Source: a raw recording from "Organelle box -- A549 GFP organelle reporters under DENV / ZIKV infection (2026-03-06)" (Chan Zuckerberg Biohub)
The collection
Live A549 human lung adenocarcinoma cells, each well carrying one GFP-tagged organelle marker, were imaged in 3D every 6 h in two uninfected wells, one Dengue-virus well and one Zika-virus well. For this marker there are 17 uninfected fields (wells A6, B6), 9 Dengue (C6) and 8 Zika (D6). Nobody chose this field for what it shows, and it may be uneventful.

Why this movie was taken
It is a no-virus reference for the infected wells. Left panel: GFP-tagged PEX3, a peroxisome marker, as the archive's maximum projection, which may not span the cells' whole depth; it is reduced in size and shown with gamma 0.7 and fixed contrast, and the brightest parts can saturate. Right panel: label-free phase reconstructed from brightfield, one plane of the same field. Spinning-disk confocal, 0.353 µm per pixel. There are only 4 frames, at 0, 6, 12 and 18 h after the first frame; cells can move, divide or detach unseen between them. Bleaching, drift and focus are not corrected. Fields of one well may overlap and are not independent replicates.

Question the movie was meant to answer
Without virus, do the distribution and brightness of the PEX3 signal, and the shape, number and arrangement of the cells, change over 18 h, and if so how?

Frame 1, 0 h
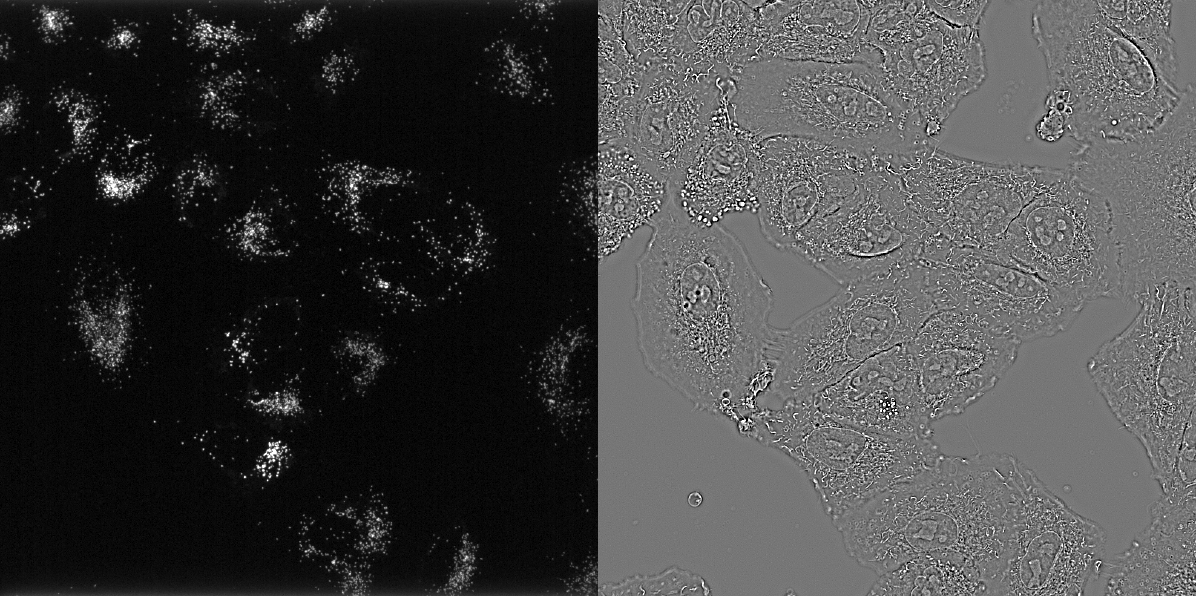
These A549 cells are flat, spreading epithelial cells, and their peroxisomes are marked by PEX3, a membrane protein that helps import other membrane proteins by docking their carrier, PEX19. Peroxisomes break down very-long-chain fatty acids, handle hydrogen peroxide and host the antiviral adaptor MAVS; other work reports that flaviviruses reduce their number (PMC8874546). This uninfected field asks how much the organelles and cells change on their own through growth, migration and division.

The cells form a connected but incomplete sheet, with about a fifth of the field still open for spreading. Most have clear nuclei and nucleoli, and none is obviously in mitosis. Peroxisomes are mostly separate puncta, concentrated beside or partly around the nucleus and sparse toward the thin margins, as expected for organelles held and moved along microtubules. Their abundance varies between neighbours: the large cell on the left edge of the island holds many dim puncta, whereas a cell in its centre has only a few bright ones. That probably reflects differences in peroxisome number and in tagged-PEX3 level. Two neighbouring compact cells are packed with refractile granules, perhaps lipid droplets, vacuoles or small surface blebs, and one carries one of the densest peroxisome crescents. Similar granule-rich compact cells occur in other uninfected fields, so the look more likely belongs to cells that have not spread than to injury.

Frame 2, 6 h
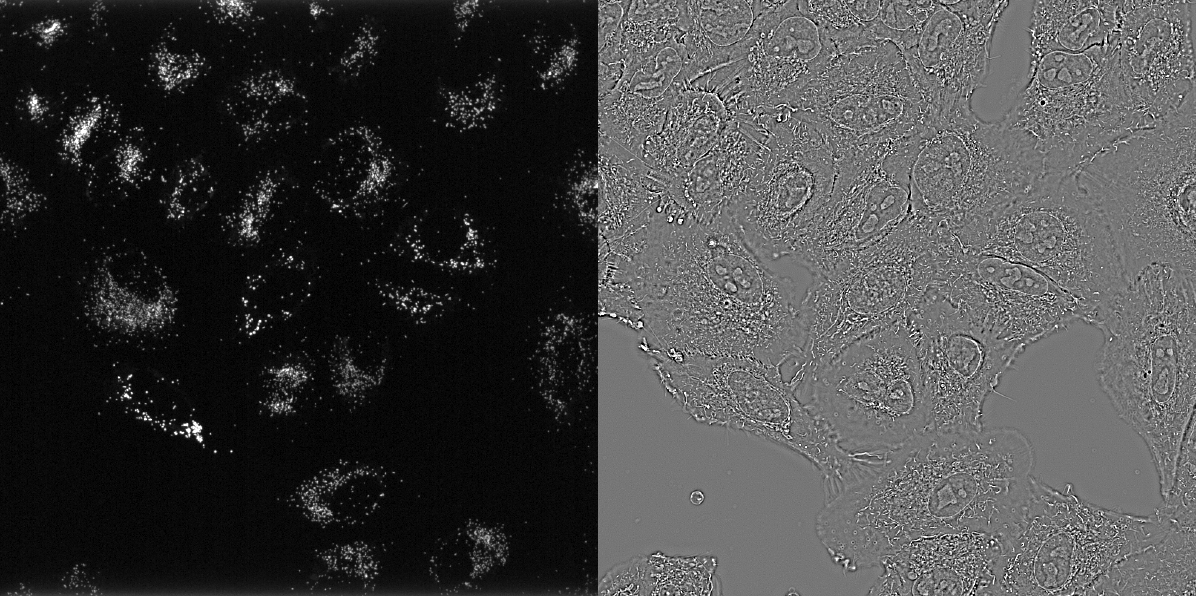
The sheet is rearranging by migration, and each cell carries its peroxisomes along. Cells have spread into the upper open space, now a narrow cleft, while the gap beside the large left-edge cell has nearly closed. The cell at the lower island edge, which held a dense bright peroxisome cluster plus a few scattered puncta, has probably crawled about 30 µm along the margin to lie against that large cell. Its peroxisomes are now strung along one side of its elongated body and packed into a few very bright clumps near the nucleus.

The large cell keeps its many dim puncta, gathered into a broader crescent beside the nucleus, and the central cell keeps its few bright ones, now spread farther around the nucleus. Such persistence suggests stable cell-to-cell differences in peroxisome number and PEX3 level, while microtubule transport and shape change probably reposition the organelles.

The granule-packed cells can no longer be recognised: only scattered granules remain nearby, where two dense peroxisome clusters now sit. They may have flattened, moved or divided unseen, so lasting stress is unsupported. Individual puncta are as bright as before, but there are about 15% more of them and the summed PEX3 signal is up by nearly a fifth, as expected when more peroxisome-bearing cytoplasm occupies the field.

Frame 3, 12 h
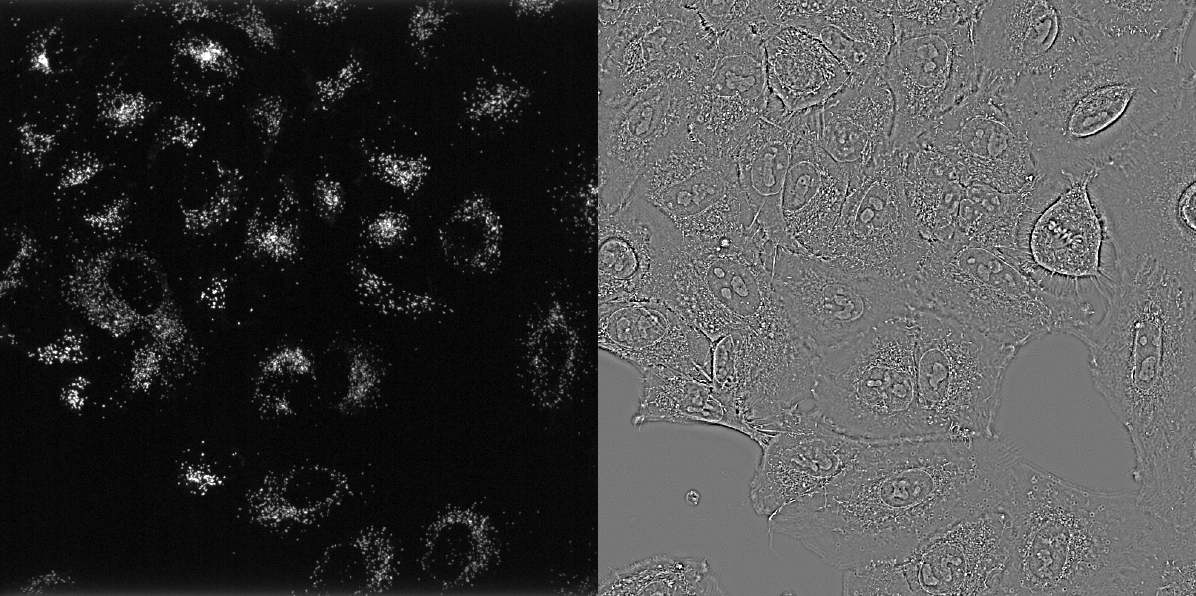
The sheet is now dividing as well as spreading. Beside the right-hand gap, one cell has rounded up on retraction fibres, and its condensed chromosomes lie in a central band, indicating prometaphase or metaphase. Its peroxisomes stay punctate and ring a PEX3-poor centre, probably because the spindle and chromosomes exclude them. In HEK293 and HeLa cells peroxisomes instead gather at the spindle poles by metaphase (PMC2633614); no such pair of clusters is seen here, so this cell may rely more on dispersal to give both daughters a share. In the crowded upper part of the sheet a second cell has drawn in its borders, with a large mottled nucleus lacking clear nucleoli and peroxisomes massed to one side; it may be preparing to divide. To the left of the mitotic cell, two close, compact cells with dense clusters may be daughters of the large-nucleus cell there at 6 h, but no division was caught.

Migration has closed the upper cleft and narrowed the right-hand gap. The large cell's dim peroxisomes now wrap more of its nucleus, whereas the likely central cell has its few bright ones gathered on one side, so repositioning is reversible and differs between cells. The elongated edge cell can no longer be traced: several cells with bright puncta now occupy that margin, consistent with division or arrival of neighbours. Summed PEX3 is about a third above 0 h because there are more puncta, not brighter ones.

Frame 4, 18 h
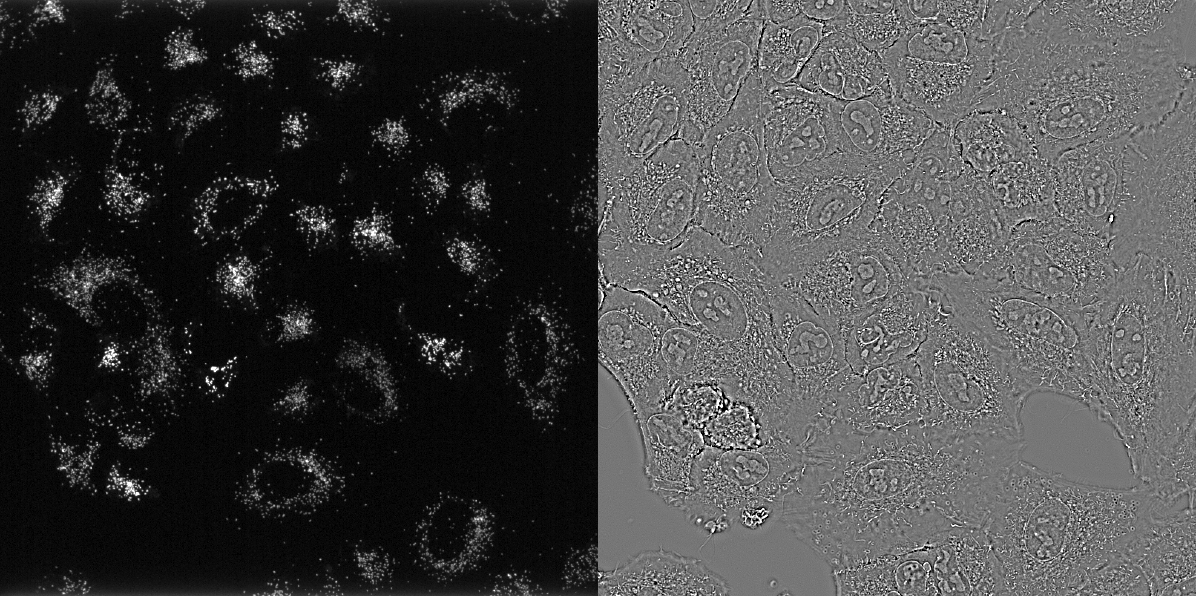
The sheet is still dividing and closing its gaps, while peroxisomes remain separate puncta. The metaphase cell has left mitosis and interphase cells occupy its place; several compact neighbours nearby, two of them with ruffled borders and indistinct nuclei as in recently divided cells, could be its daughters, though cytokinesis went unseen. The drawn-in upper cell has been replaced by two small abutting cells whose PEX3 totals are nearly equal and together close to its own, as expected if it divided and shared its peroxisomes evenly. The left cell of the central pair has likewise probably divided, but there the upper of the two smaller cells carries about twice the PEX3 signal of the lower, so any sharing was uneven.

Cells have advanced into both remaining gaps, leaving only about a twentieth of the field open. Near the left one, two adjacent cells have rounded into granular, refractile bodies with sparse, rather dim PEX3 puncta; they could be late-dividing sisters or dying cells, and fragments at the nearby edge do not settle which.

The large cell keeps its abundant dim peroxisomes. The probable central cell has moved toward the lower cells, its few bright peroxisomes now lying on both sides of its nucleus, some touching or clumped. Over 18 h without virus, puncta became about 40% more numerous and summed PEX3 rose by nearly half, while the typical punctum stayed equally bright: the field gained cells and peroxisomes rather than brighter organelles.

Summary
A549 cells migrate and divide to fill free space, carrying along peroxisomes that are repositioned as each cell changes shape, probably along microtubules. At 0 h a loose, gapped sheet held separate PEX3-marked peroxisomes gathered beside or around nuclei, with number and brightness differing between neighbours. By 6 h cells had spread into the upper space and the gap beside the large left-edge cell had nearly closed. By 12 h the upper cleft was closed, one cell stood in prometaphase or metaphase with peroxisomes ringing a PEX3-poor centre, and another had drawn in as if about to divide. By 18 h the first had left mitosis, two small abutting cells stood where the second had been, and the remaining gaps had narrowed. The large cell kept many dim peroxisomes throughout; the probable central cell kept a few bright ones, some touching or clumped at 18 h. Two granular, rounded cells also appeared then, either late-dividing or dying. Divisions and arrivals between frames went unseen, so most lineages remain uncertain.

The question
Largely answered for this field. Without virus, cell arrangement clearly changes: open space falls from about a fifth of the field to about a twentieth, and perinuclear PEX3 clusters rise by eye from about thirty to about forty through division, immigration or both. Total PEX3 rises with them, by nearly half over 18 h, and detected puncta by about 40%, while the typical punctum keeps its brightness. The gain is therefore in cells and peroxisomes, with no sign of a large change per cell. Three other uninfected fields, from both wells, behave alike: summed PEX3 ends 40 to 84% higher as open space shrinks, and punctum brightness shifts by less than a tenth. Peroxisomes stay punctate and perinuclear except in mitosis, but shift between crescents, rings and compact clusters. Saturation, bleaching, focus and incomplete projection depth could hide modest changes, and crowded puncta are undercounted. Whole-field PEX3 cannot be compared with infected wells unless cell number is matched.

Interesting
1. Peroxisome layout seems to follow cell spreading. The typical cluster tightens from about 6.8 to 5.8 µm radius over 18 h, and similarly in the three other uninfected fields; at 18 h, clusters with closer neighbours tend to be tighter. Crowding may reshape microtubules, taller cells may simply stack puncta in projection, and dividing a fuller field between more clusters shrinks the measure somewhat. Moderately sure of the pattern, unsure of the cause. Test with micropatterned cells of set area, 3D segmentation and nocodazole; infected comparisons should match density.

2. The few-bright and many-dim states appear to last 18 h. The large cell's typical punctum stays at about the same low brightness, and the central cell never shows more than about fifty puncta. They could reflect tagged-PEX3 dose, altered peroxisome fission or clustering; in yeast, high Pex3 clusters peroxisomes (PMC12238565). Fairly sure for the large cell, less so for the central one, whose identity is probable. Test by minute-scale tracking, PMP70 or catalase staining, and perturbing PEX11β or DRP1.

3. Mitotic A549 cells here seem to disperse peroxisomes around the spindle rather than gather them at its poles, as HEK293 and HeLa cells do (PMC2633614). Two dividing cells in another uninfected field also hold them around a PEX3-poor centre. Sharing may then vary: one likely daughter pair has nearly equal PEX3, another differs about twofold. Low confidence, because every cytokinesis was missed. Test by imaging mitoses every few minutes with a chromatin marker and counting peroxisomes per daughter against random partitioning.

